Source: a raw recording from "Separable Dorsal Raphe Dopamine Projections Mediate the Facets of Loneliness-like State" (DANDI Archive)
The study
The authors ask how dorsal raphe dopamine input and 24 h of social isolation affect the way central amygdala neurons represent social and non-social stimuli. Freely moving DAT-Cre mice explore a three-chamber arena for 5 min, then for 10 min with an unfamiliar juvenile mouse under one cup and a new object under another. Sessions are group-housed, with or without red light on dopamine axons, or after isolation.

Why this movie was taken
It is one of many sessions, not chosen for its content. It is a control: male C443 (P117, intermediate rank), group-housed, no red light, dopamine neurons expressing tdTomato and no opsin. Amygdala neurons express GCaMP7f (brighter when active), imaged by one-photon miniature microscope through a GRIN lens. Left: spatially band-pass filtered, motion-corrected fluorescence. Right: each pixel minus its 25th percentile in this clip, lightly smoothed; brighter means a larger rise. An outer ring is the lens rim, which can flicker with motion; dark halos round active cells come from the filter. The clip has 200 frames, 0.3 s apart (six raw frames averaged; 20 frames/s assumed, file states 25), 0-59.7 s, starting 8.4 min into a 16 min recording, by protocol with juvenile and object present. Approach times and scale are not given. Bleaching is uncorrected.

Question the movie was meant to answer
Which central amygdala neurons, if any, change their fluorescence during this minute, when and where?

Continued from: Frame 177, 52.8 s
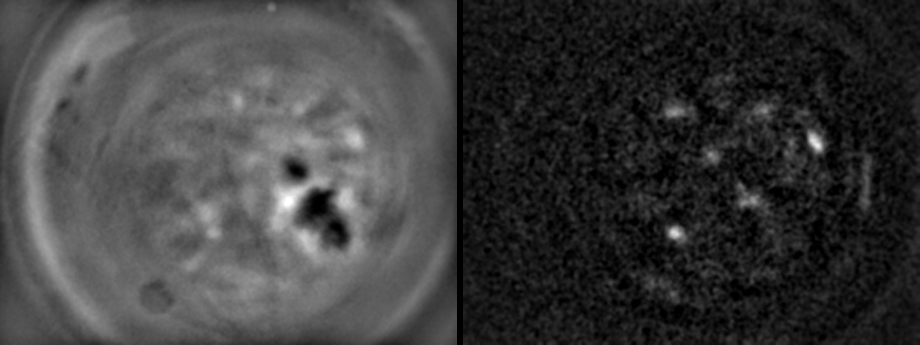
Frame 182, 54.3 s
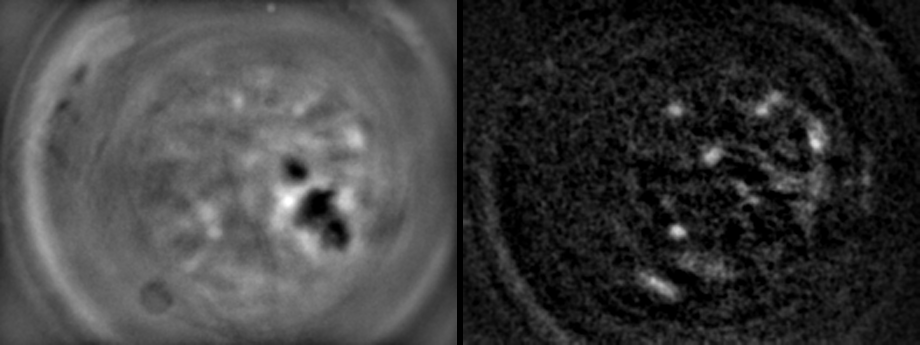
More amygdala neurons are probably joining those already active, making this a small multi-cell episode. The central spot strengthens gradually through 54.0 s while the tissue is fairly calm. The weak spot toward the lens edge brightens by 53.4 s and gains an adjoining peak, which lies where the lens-edge cell fired at about 6–12 and 28–32 s. The pair is therefore probably that neuron, weakly active again, beside a separate neighbour. An elongated patch near another lens margin also builds over the whole interval, as a blurred, off-axis neuron accumulating calcium might, although edge displacement could add to it.

The two established cells hold fairly steady to 53.7 s, which probably requires continued spiking. By 54.3 s, rim arcs and dark mottling return, the off-axis cell smears along the margin and the first cell dips. That change of shape, and part of the final brightening of other spots, may therefore be movement. The weak signal beside the large dark patch holds its level but changes outline, so low-rate firing in the cell there remains plausible beside some displacement.

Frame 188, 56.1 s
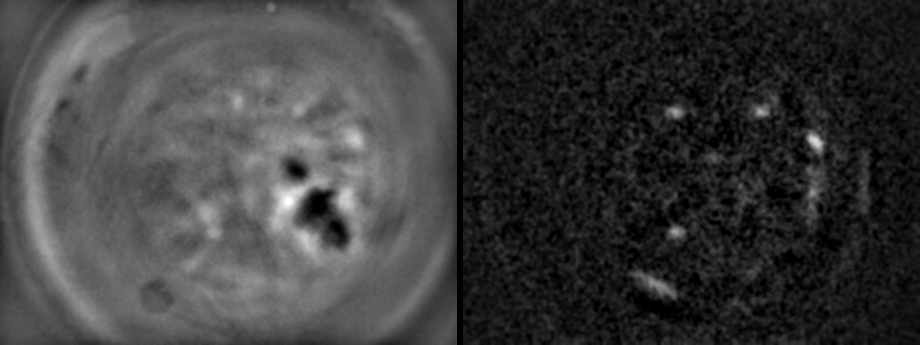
The small amygdala ensemble is thinning cell by cell. The central neuron falls furthest, declining steadily from 54.3 s to about a third of that level at 56.1 s. Most of that decline follows the collapse of rim arcs and mottling by 54.9 s, so calcium clearance after firing slowed or stopped is likelier than displacement.

The off-axis cell beside the lens margin stays bright and compact once the tissue calms, so its smear was movement but its continuing signal probably reflects spiking. The first cell, across from the large dark patch, dims only gradually. Such unequal time courses argue against an abrupt common shut-off, though they leave the roles of input and local inhibition open.

The weaker spot toward the lens edge persists while its adjoining peak, the previously active lens-edge cell, drops to about half. Two neighbours that fade at different rates are easier to explain as separate cells than as one shifting source. The weak signal beside the large dark patch also halves. The elongated patch near another margin survives the settling but weakens, compatible with a blurred neuron. The faint bands beside the nearby margin could be incomplete tissue return.

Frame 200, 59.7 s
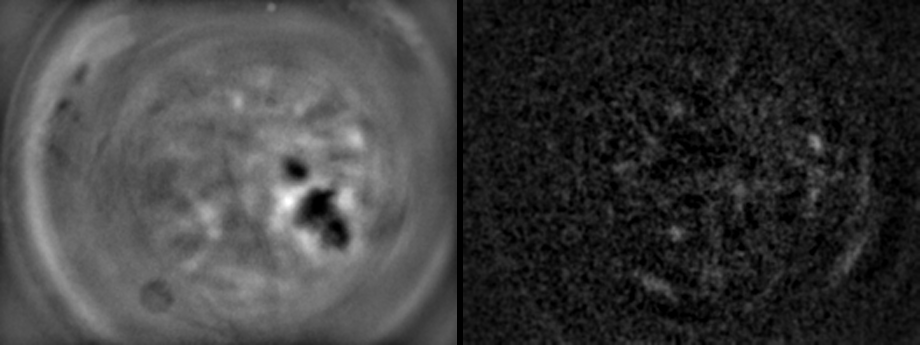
The small amygdala episode is ending, with the remaining neurons clearing calcium at different rates. The spot toward the lens edge dims from 56.7 s and reaches its low level by about 59 s; another farther inward falls to about half by 57.0–57.6 s and then lingers faintly. Rim arcs build during part of that fall, but the lens-edge spot does not recover in the calmer tissue at 59.1 s, so reduced firing is likelier than displacement. The first cell, across from the large dark patch, fades gradually but remains faintly visible at 59.7 s, as tapering low-rate spikes would produce.

The off-axis cell beside the lens margin holds its level until about 57.9 s, then falls over the next second to a little over half and stays there at 59.7 s. The decline is smooth and occurs while the rim is calm, so it fits slowing spikes and calcium clearance; the dark border weakening beside it may partly be the filter's halo shrinking with the cell. The curved band near the dark patches at 56.7 s is brief and looks mechanical. The elongated patch dims slowly, compatible with a blurred neuron.

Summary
Central amygdala neurons are mostly GABAergic. They inhibit one another and send output to regions controlling responses to salient stimuli. Firing admits calcium, which GCaMP7f reports with some delay. In this control session, activity came in sparse, overlapping episodes separated by quiet. After weak early signals, several neurons became active from about 5 s. The strongest, across from the large dark patch, peaked near 8 s and stayed raised for well over 10 s. A cell beside that patch switched on at 12.0–12.6 s and took about 8 s to fall to roughly half. The group was nearly silent by 25.8 s. The lens-edge cell, already active at about 6–12 s, then responded alone at about 28–32 s. An off-axis cell beside the lens margin followed at 32–33 s and faded over about 10 s. The widespread brightening at 45.3–46.5 s was tissue movement. A second, smaller episode began at about 47.1 s, reused several of the same cells and was fading cell by cell at 59.7 s. The unequal rises and falls suggest differing inputs or excitability. In slices of the lateral central amygdala, about 29% of tested connections are inhibitory and one neuron can halt another's firing [PMC5364643], but nothing here demonstrates mutual inhibition.

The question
Partly answered. About a dozen compact sites, probably neurons, changed fluorescence while most of the field did not. The 12.6 s frame is the clearest: sites across from the large dark patch, beside it, and past the small dark patch are all bright in fairly calm tissue. The first brightened again at 47.1–49.5 s and is faint at 59.7 s. The 46.8 s frame shows the low level between episodes. The site beside the lens margin responded twice, from 32.1 s and from 49.2 s. Rim movement altered its brightness, but its first rise came in fairly calm tissue and its signal outlasted every jolt, so a blurred neuron is the better reading. The elongated patches at other margins remain ambiguous. Exact cell numbers, spike rates and any link to the juvenile or object cannot be determined.

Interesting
1. Some cells stay above half of their peak for about 7–8 s, while two others, past the small dark patch and beyond the large one, halve in about 1.5 s. The same indicator reports both, so its own decay cannot explain the long ones. Sustained excitation, intrinsic excitability or slow calcium clearance could. I am fairly confident of the durations, but not of the cause. Slice recordings with simultaneous GCaMP imaging, or in vivo electrophysiology, could separate these.

2. Cells recur in changing company. The site across from the large dark patch responded strongly in both episodes. The lens-edge cell was active early, then alone, then weakly near 54 s. The central cell was raised at the start and again at 53–55 s. The cell beside the patch dominated the first episode and returned at about a quarter of its peak at 51.0 s. Overlapping ensembles may recombine as input or behavioural state changes. I am fairly confident that these are the same cells, since their positions match, and unsure that the grouping has meaning. Extracting traces from the full session, aligning them to behaviour and comparing coactivity with time-shifted controls would test this.

3. The off-axis cell's second rise began as the tissue moved, while its first did not. Earlier jolts changed brightness there by no more than about a quarter of its peak, so displacement is unlikely to account for either response. It might still be driven when the mouse moves. I am moderately confident of the neural part and have low confidence in a movement link. Head acceleration, together with a calcium-independent reference signal in the same cells, could test it.

